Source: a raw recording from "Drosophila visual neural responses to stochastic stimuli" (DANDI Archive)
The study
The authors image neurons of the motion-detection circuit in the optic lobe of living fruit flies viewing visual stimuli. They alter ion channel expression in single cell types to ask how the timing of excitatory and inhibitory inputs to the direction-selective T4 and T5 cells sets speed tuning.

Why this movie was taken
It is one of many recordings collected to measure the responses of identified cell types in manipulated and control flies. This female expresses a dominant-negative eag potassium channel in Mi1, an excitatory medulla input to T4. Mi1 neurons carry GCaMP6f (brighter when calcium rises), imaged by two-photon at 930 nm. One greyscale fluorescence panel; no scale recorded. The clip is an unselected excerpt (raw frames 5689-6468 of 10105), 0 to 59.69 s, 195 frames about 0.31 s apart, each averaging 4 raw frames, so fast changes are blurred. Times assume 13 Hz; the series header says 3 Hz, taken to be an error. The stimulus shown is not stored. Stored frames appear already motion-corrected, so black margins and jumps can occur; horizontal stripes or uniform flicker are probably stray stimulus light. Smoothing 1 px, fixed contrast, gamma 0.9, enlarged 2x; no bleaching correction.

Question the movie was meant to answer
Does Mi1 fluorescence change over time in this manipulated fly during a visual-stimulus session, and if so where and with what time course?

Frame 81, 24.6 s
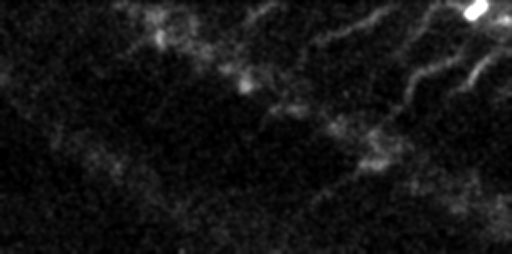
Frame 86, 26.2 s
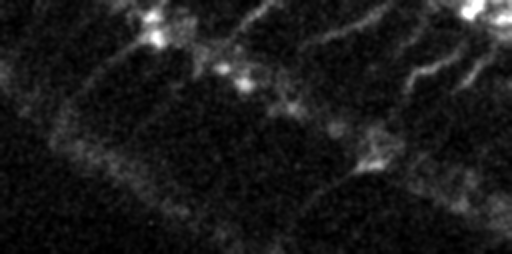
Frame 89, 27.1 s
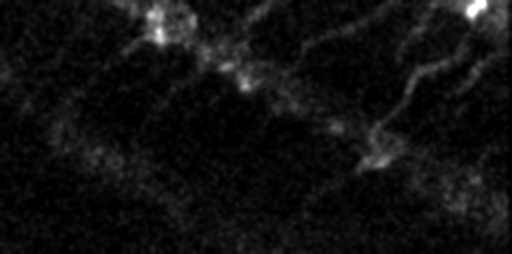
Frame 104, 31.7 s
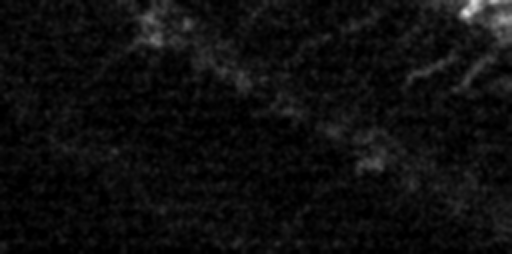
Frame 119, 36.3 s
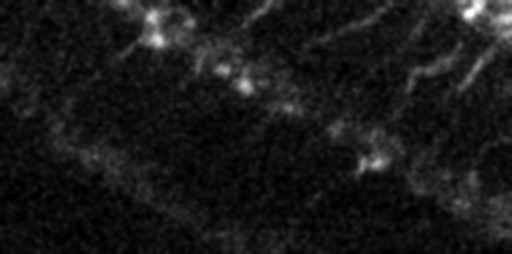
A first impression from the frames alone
Sub-second Mi1 changes share direction with jumps in stray display light, so the apparent flicker may contain the response to a stochastic stimulus. Seen: within stripe-free phases, arbors and the dark tissue between them often change together. Both are brighter at 26.2, 36.3, 38.5 and 48.3 s, and both darker at 27.1, 36.9 and 46.8 s. The earlier measurement found about three times larger frame-to-frame light jumps in this half, with a similar mean. Known: Mi1 responds to light increments, and the dandiset concerns stochastic stimuli. Inference: if the display flickers over a large area, stray light is a partial record of luminance, and the fast Mi1 changes previously put down to focus could be responses to it. The unstored stimulus might then be partly recoverable from the recording, allowing Mi1 response timing (the quantity eag block should alter) to be estimated. Additive stray light in the arbor pixels is the main alternative.

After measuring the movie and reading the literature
Stray screen light predicts fly neuron flicker
Light leaking from the fly's display into the microscope jumps randomly in alternate five-second periods, and in three of six recordings, including this one and a control, Mi1 neurons also respond to it about a third of a second later, so part of their apparent flicker is a real response to the unstored stimulus.

Mi1 neurons signal light increments to the motion-detecting T4 cells. The first reader saw the Mi1 arbors of this eag-blocked fly and the empty tissue between them brighten and dim together, and proposed that stray display light is a partial record of a stimulus to which Mi1 responds. The proposal holds for this movie and two of five others; in three of five it was not demonstrated.

What could not be tested comes first: no stimulus log exists, only four-frame averages are available, and the main movie's own cross-fly comparison is not significant (0.21, p=0.135).

The recording alternates striped phases with nearly steady dark light and stripe-free phases with the same mean but 3.5 times larger jumps. Dark tissue has the stated sign in all seven named frames and the subtracted arbors in six.

After subtracting dark light row by row, arbor fluorescence correlates with light in the same frame (0.53) and 0.31 s later (0.59), but not one frame before (0.09). This holds in six of six stripe-free phases; in striped phases the lagged weight vanishes (-0.01). Eight of eight arbor regions show it and a dark patch does not; its strength follows GCaMP brightness. Simulated stray light, carried through scanning and averaging, gives only a zero-lag peak; a response decaying over 200 ms gives the observed shape. Leaked arbor light would be symmetric. The same-frame part remains a mixture.

The control and the Shaker-blocked fly pass the same test. Fly eagDN C has a lag in both kinds of phase, so it is not specific; eagDN B and the other recording under this subject id have none.

Three of fifteen movie pairs share a light sequence, so arbors in one fly can be compared with light recorded in another, where leakage within an image is impossible. Over all six such comparisons the mean correlation is 0.31 at zero and 0.27 at one frame, against -0.12 one frame before, with none of 1000 nulls as large. Individually the one-frame value is significant in three of six.

Thus part of the fast Mi1 flicker here is very probably a calcium response to random luminance. That it is wide-field is inferred, and nothing is shown about how eag block alters timing.

Biologically this is expected: full-field stochastic flicker with Mi1 imaged at about 13 Hz, and stimulus bleed-through, are published with voltage and glutamate indicators (PMC6823504). The source paper could not be opened. What is left is practical: a dataset without stored stimuli carries a partial, sometimes repeated copy of them.

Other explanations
1) Additive stray light: present (lag-0 slope about 1 in dark tissue), but simulated scanning plus 4-frame averaging gives only a zero-lag peak (-0.06/0.61/-0.05), while a 200 ms-decay response gives 0.51/0.50 at lags 0/+1, like the main movie's 0.53/0.59. Sole cause: about 3%.
2) Arbor light leaking into dark pixels: simulated leak is symmetric (0.18/0.59/0.18) and cannot cross between flies. Likely contributes at lag 0: striped phases have a same-frame weight too (main 0.47), and it may explain eagDN B. Sole cause: about 3%.
3) Focus, motion or spontaneous activity: registered shifts are small (sd 0.17, 0.56 px). It would not follow the light nor match another fly's light. Probably behind slow changes in striped phases, where own past predicts (0.49). Sole cause of the lag: about 2%.
4) Averaging or duplicated frames: no duplicates, dark light autocorrelation 0.03, simulation negative. Excluded.

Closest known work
PMC6823504 (passages opened), 'Using slow frame rate imaging to extract fast receptive fields'. Same: Drosophila Mi1, full-field binary stochastic flicker (120 Hz; 60 Hz for glutamate), two-photon at about 13 Hz, Mi1 filters by reverse correlation using within-frame timing, and 'mild bleed-through from the visual stimulus was subtracted' for linescans. Differs: voltage (ArcLight) and glutamate (iGluSnFR) rather than GCaMP6f; no channel manipulation in the passages read; stimulus known, not read from stray light. Left as new: only the blind readout of the stimulus from stray light in this dataset and its recurrence between recordings.
PMC9474608: source paper, tried, not available. PMC4299654 and PMC7864920: search hits only, not opened.

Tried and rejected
A dark mask pooled over rows gave a lower lag-0 correlation, because stray light differs with scan row; replaced by row-local subtraction.
Matching single phases by mean light reached r=0.99, but a shuffled null reached 0.98; only the row-resolved whole-overlap match is used. Pairs with z<5 are not counted, e.g. the same-subject recording vs eagDN C (z=4.2). One counted pair (eagDN B/C) also matched at 0.34 in striped phases.
Against the reading: lag asymmetry also in striped phases of eagDN C (p=0.016), control (0.014) and eagDN B (0.047); r(+1)>r(-1) in striped phases of the control 6 of 7 and eagDN C 6 of 6, though the control's regression lag there is not significant. Cross-fly traces have large negative values at some other lags (-0.56 for eagDN C on B light at +2). A first pooling of matched phases gave 0.51 at lag 0 but only 0.14 at +1.

